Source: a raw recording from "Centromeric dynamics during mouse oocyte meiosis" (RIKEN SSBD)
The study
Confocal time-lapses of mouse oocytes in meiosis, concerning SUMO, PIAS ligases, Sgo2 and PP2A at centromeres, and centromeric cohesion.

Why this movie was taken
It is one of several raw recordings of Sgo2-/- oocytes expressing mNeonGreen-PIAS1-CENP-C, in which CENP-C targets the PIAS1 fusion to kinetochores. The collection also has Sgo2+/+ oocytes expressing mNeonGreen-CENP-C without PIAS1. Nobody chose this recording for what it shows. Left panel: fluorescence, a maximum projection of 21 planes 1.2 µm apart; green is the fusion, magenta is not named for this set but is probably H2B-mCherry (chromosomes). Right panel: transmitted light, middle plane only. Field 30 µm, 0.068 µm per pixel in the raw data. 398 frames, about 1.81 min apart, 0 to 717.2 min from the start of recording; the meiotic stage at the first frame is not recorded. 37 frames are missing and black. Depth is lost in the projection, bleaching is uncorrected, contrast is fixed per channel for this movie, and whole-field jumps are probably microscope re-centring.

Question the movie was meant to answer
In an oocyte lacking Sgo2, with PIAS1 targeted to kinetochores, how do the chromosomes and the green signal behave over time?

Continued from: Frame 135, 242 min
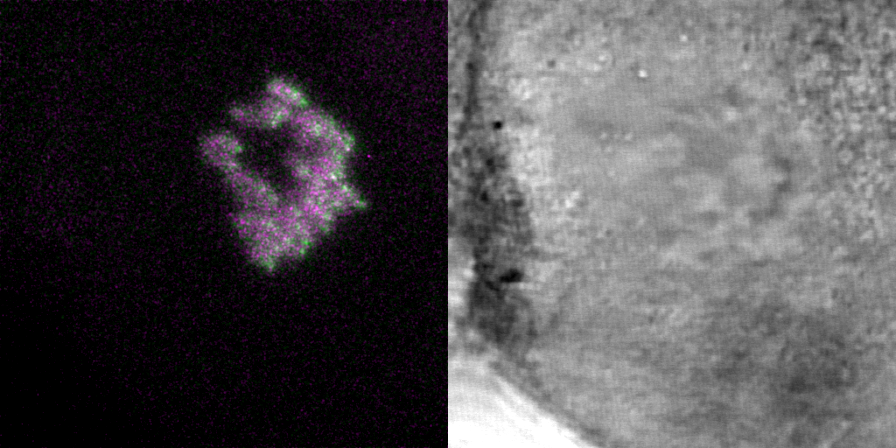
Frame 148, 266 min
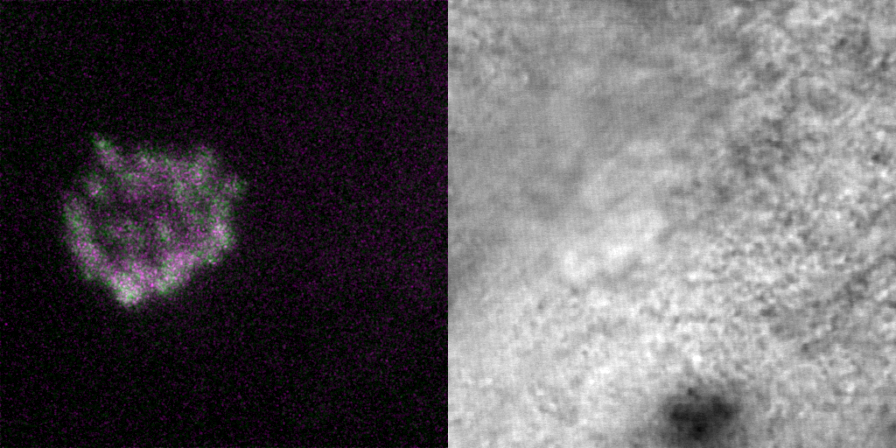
The chromosomes still in view are probably in telophase I, turning as a group so that their ring is seen more face-on. Between 246 and 253 minutes the open-sided ring became a round rosette about 11–12 µm across, and chromosome bodies appeared in its formerly empty centre. Tilting could bring this about, as could chromosomes settling inward. Its breadth did not shrink, so the packing I described at 242 minutes was at least partly a matter of viewing angle.

From 258 minutes the bodies blurred into one another. Mouse oocytes normally keep chromosomes condensed between the two divisions, so crowding or focus is likelier than true decondensation.

PIAS1-CENP-C remains spread over chromatin, with few distinct foci. Those left lie at several points around the rim, so kinetochores no longer clearly lead toward one pole. Granular cytoplasm now reaches closer to the chromosomes, as expected if the spindle region is contracting, though the optical plane may differ. The furrow left the field by 253 minutes, so completion of cytokinesis cannot be judged, nor can sister separation.

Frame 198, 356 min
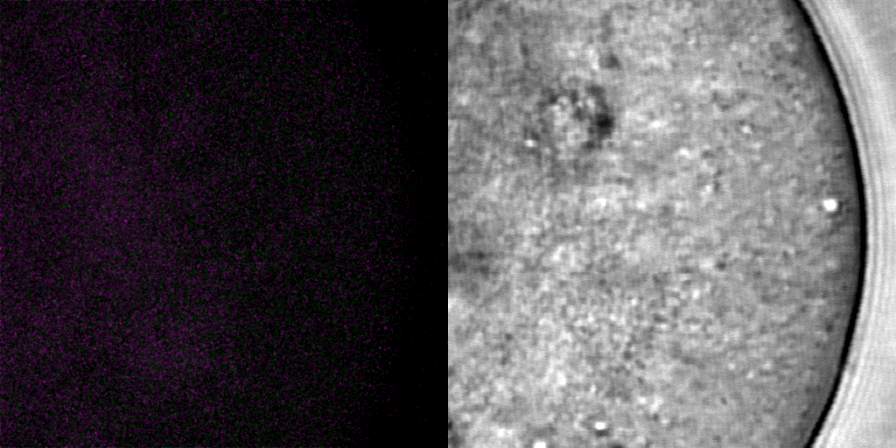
The chromosomes have probably passed from telophase I into prometaphase II, scattering as a new spindle forms. Their rosette opened at one side by 280 minutes, extended an arm tipped with PIAS1-CENP-C foci by 296, and by 311 had broken into irregular clusters and separate bodies over roughly 14 × 18 µm, against 12 µm at 266. The compact bodies then support the view that chromosomes stayed condensed through the earlier blurring. They lie beside a broad organelle-poor zone, and faint fibres ran toward the cortex at 280, though whether these were old or new spindle is unclear.

The fusion's broad chromatin signal fell by about half relative to the chromosome label between 275 and 313 minutes, while small foci stood out again. Rising Cdk1 activity may confine it to kinetochores; because foci regained contrast against chromatin, bleaching alone would not explain this. Such scattering would suit unpaired sisters lacking Sgo2, but normal prometaphase II also disperses chromosomes, and single chromatids are not resolved.

By 325 almost nothing remained in view, a few bodies showed at the field edge between 331 and 347, and none are visible at 356. They have left the imaged volume; the cytoplasm and smooth cell edge look intact, with no sign of lysis.

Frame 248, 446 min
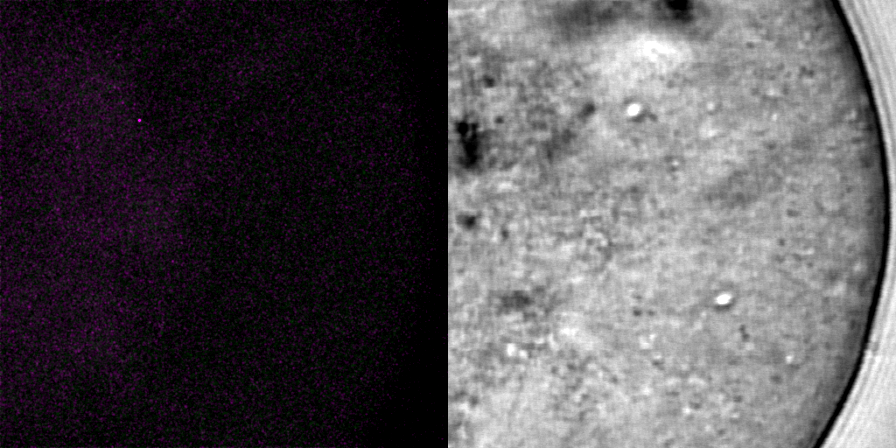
The oocyte remains alive-looking and intact, but its meiotic stage can no longer be followed because no chromosomes or PIAS1-CENP-C foci return to the imaged volume. The fluorescence holds only a faint diffuse haze, stronger toward the cell interior; this could be unbound H2B-mCherry, autofluorescence or light from chromosomes out of focus. Their absence most likely reflects where the microscope is looking, rather than chromatin loss.

The cytoplasm stays active. Dark, grainy organelle clusters, some about 3–4 µm across, lie in the interior at 387–416 minutes, and the pattern of clusters and granules differs at each time shown. Cytoplasmic flow and organelle transport could produce this, as could cell rotation or a changing optical plane. A finer-grained zone persists beneath the smooth cell edge, with no furrow, blebbing or lysis there.

Nothing here tests the prometaphase II interpretation, and whether sisters stayed paired remains unanswered.

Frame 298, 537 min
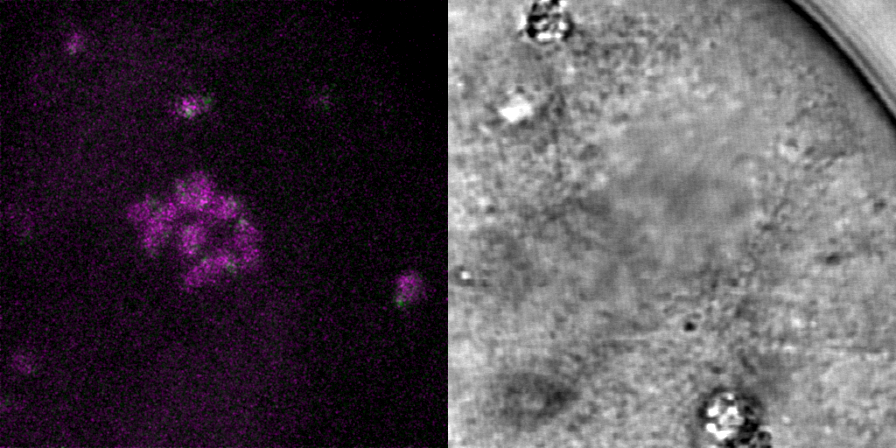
The oocyte is probably in a failing prometaphase or metaphase II: a spindle gathers most chromosomes while several lie outside it. Chromosomes re-enter the imaged volume by 477 minutes, confirming that they had moved out of view rather than been lost. A loose, open-sided group becomes a ring around an empty centre by 522, then a cluster 8–9 µm across with a body in its middle by 537. It lies in a smooth, organelle-poor zone that probably holds the spindle, perhaps seen nearly end-on.

At least four small bodies lie 8–15 µm from the cluster centre, mostly over granular cytoplasm. One carries PIAS1-CENP-C at a single edge, as a lone telocentric chromatid would. Sisters that separated at anaphase I without Sgo2 cannot biorient and would scatter like this, so premature sister loss becomes more likely. Blurred dyads or depth overlap could still mimic it, the bodies cannot be counted reliably, and targeted PIAS1's contribution remains untested.

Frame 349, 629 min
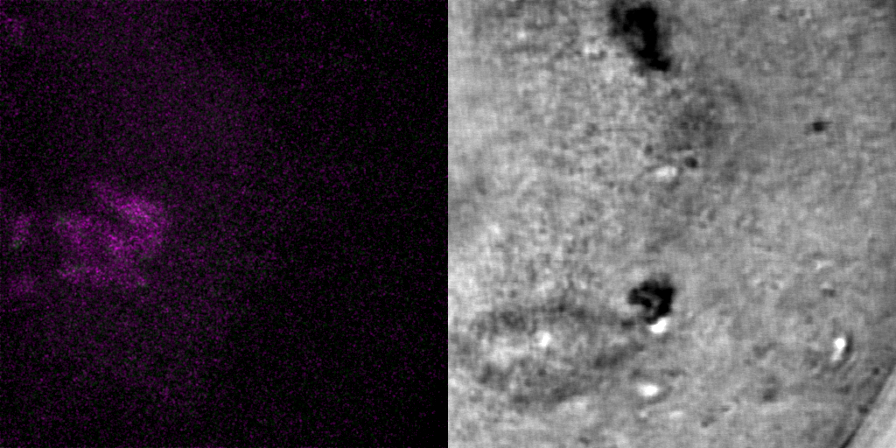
The oocyte probably holds an incomplete metaphase II-like plate, with many chromosomes stranded outside it. By 553 minutes the 8–9 µm ring has become a bar of similar length but only about 3 µm wide, as expected if the spindle turned and showed its plate edge-on. This supports the nearly end-on view suggested at 537.

At 567 minutes three bodies still form a row, while at least six others lie up to about 17 µm away, some approaching the cortex. Such persistent scatter favours unpaired chromatids that cannot biorient. Several carry PIAS1-CENP-C mainly on one side, but a V-shaped body could be a dyad or two overlapping chromatids, so loss of sister cohesion remains probable rather than shown.

From 582 minutes the central group fades and breaks up, then reappears by 629 as a dim, streaky mass about 7 µm across. Drift to the edge of the imaged depth is likelier than decondensation, since outlying bodies stayed compact until at least 614. No anaphase II segregation is established.

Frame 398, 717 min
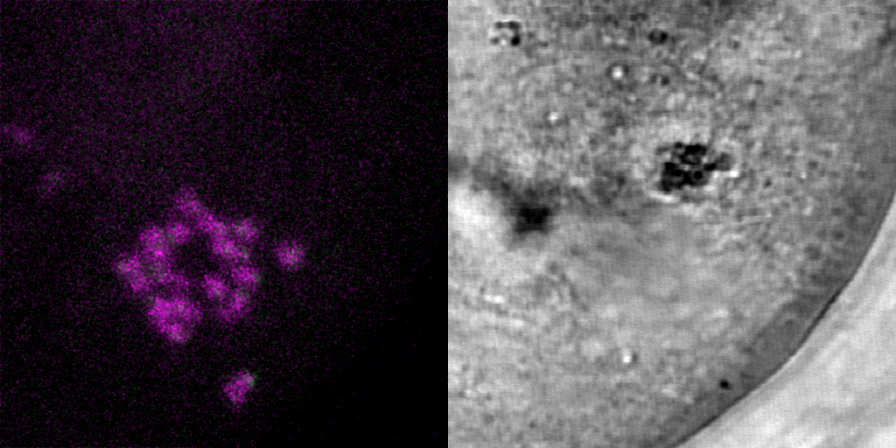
The oocyte probably ends the recording still held at metaphase II, with most chromosomes on a spindle again seen nearly end-on and several stranded outside it. They left the imaged volume by 643 minutes apart from one or two stray bodies. They began re-entering at 688, and by 717 formed a ring about 10 µm across around an open centre, over a smooth, organelle-poor zone. Their compact bodies support depth, not decondensation, as the cause of the blur at 629.

The ring's similar breadth since 522 minutes suggests a maintained arrest, as expected in unfertilised oocytes, and no anaphase II is seen, although an end-on projection could superimpose two groups.

At least four bodies lie 6–15 µm from the ring's centre, and one near the cortex carries PIAS1-CENP-C at a single edge. This persistent scatter suits lone chromatids from premature sister separation without Sgo2. Chromatids cannot be counted, however, so that remains probable, and this recording cannot isolate PIAS1's contribution.

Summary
In meiosis I, microtubules pull homologous kinetochores toward opposite poles while crossovers and arm cohesin resist; separase then removes arm cohesin. Sgo2–PP2A normally protects centromeric cohesin so that sisters stay paired until meiosis II.

Here about 20 condensed bodies, probably bivalents, were scattered at 0 min. By 29–43 min many had PIAS1-CENP-C foci at opposite ends, suggesting biorientation; part of this change may be the spindle turning into view. Around 72–90 min, in side view, bivalents slid along the axis without keeping a tight plate. From about 105 min the spindle tipped, stood nearly end-on at 125–134 min, then turned out again, in a direction that cannot be told. Anaphase I began at 217–220 min; the cell edge bulged at 220–222 and a boundary consistent with a polar-body furrow appeared at 238–242 min. The chromosomes still in view, probably the oocyte's own, formed a rosette by 253–266 min, scattered by 311 min, then left the imaged volume. From 477 min they returned, forming a ring by 522, a bar at 553 and a ring again at 717 min, with several bodies stranded outside. This is probably an incomplete metaphase II arrest.

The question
The movie answers partly. Bivalents bioriented (29–107 min) and homologues separated (217–238 min), so cohesion held bivalents together until anaphase I despite Sgo2 loss. Strays at 537–614 and 717 min, some with fusion signal on one side, suggest sisters had separated prematurely, as expected when Rec8 is lost at anaphase I onset without Sgo2 [PMC8629431]. Three other oocytes of the same genotype and fusion also scatter their chromosomes after meiosis I, whereas a Sgo2+/+ oocyte with CENP-C alone gathers a plate about two hours after anaphase. Single chromatids could still not be resolved or counted. The fusion marked kinetochores through meiosis I, spread over chromatin at 219–229 min, became more focal by 311 min and was dim at 717 min, when bleaching and depth may contribute. Because the control differs in both genotype and fusion, these recordings cannot separate PIAS1's effect from Sgo2 loss.

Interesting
1. The array looked wide and ragged just before anaphase I (173–215 min), yet kinetochore pairs were only 3–3.7 µm apart against 4–5 µm in side view. A tilted plate would explain both, so a checkpoint that tolerates misaligned bivalents, as known in mouse oocytes [PMC3898714], is not shown here. Confidence in the tilt is moderate. Depth-resolved tracking with labelled microtubules would settle it.

2. The fusion roughly doubled on chromatin relative to the chromosome label within about 14 min of anaphase onset, then fell by half between 275 and 313 min. CENP-C without PIAS1 does the same in a Sgo2+/+ oocyte, though its foci stay sharper, so neither PIAS1 nor Sgo2 loss is needed. Falling and rising Cdk1 activity is a guess at the cause. Cdk1 inhibition in metaphase and ligase-dead PIAS1 would test it.

3. A diffuse fusion-channel patch lay off the chromosomes (clear from 43 min), was hidden while the spindle stood end-on, reappeared on the opposite side from about 135 min and vanished as anaphase began (217 min). Sister oocytes show such patches on both sides of the chromosomes along the spindle axis, and Sgo2+/+ oocytes with CENP-C alone show paired thread-like bodies, so a spindle-associated pool of CENP-C fusion is likelier than a PIAS1-specific one. Confidence in its identity is low to moderate. Uninjected oocytes, pole markers and FRAP (fluorescence recovery after photobleaching) would help.

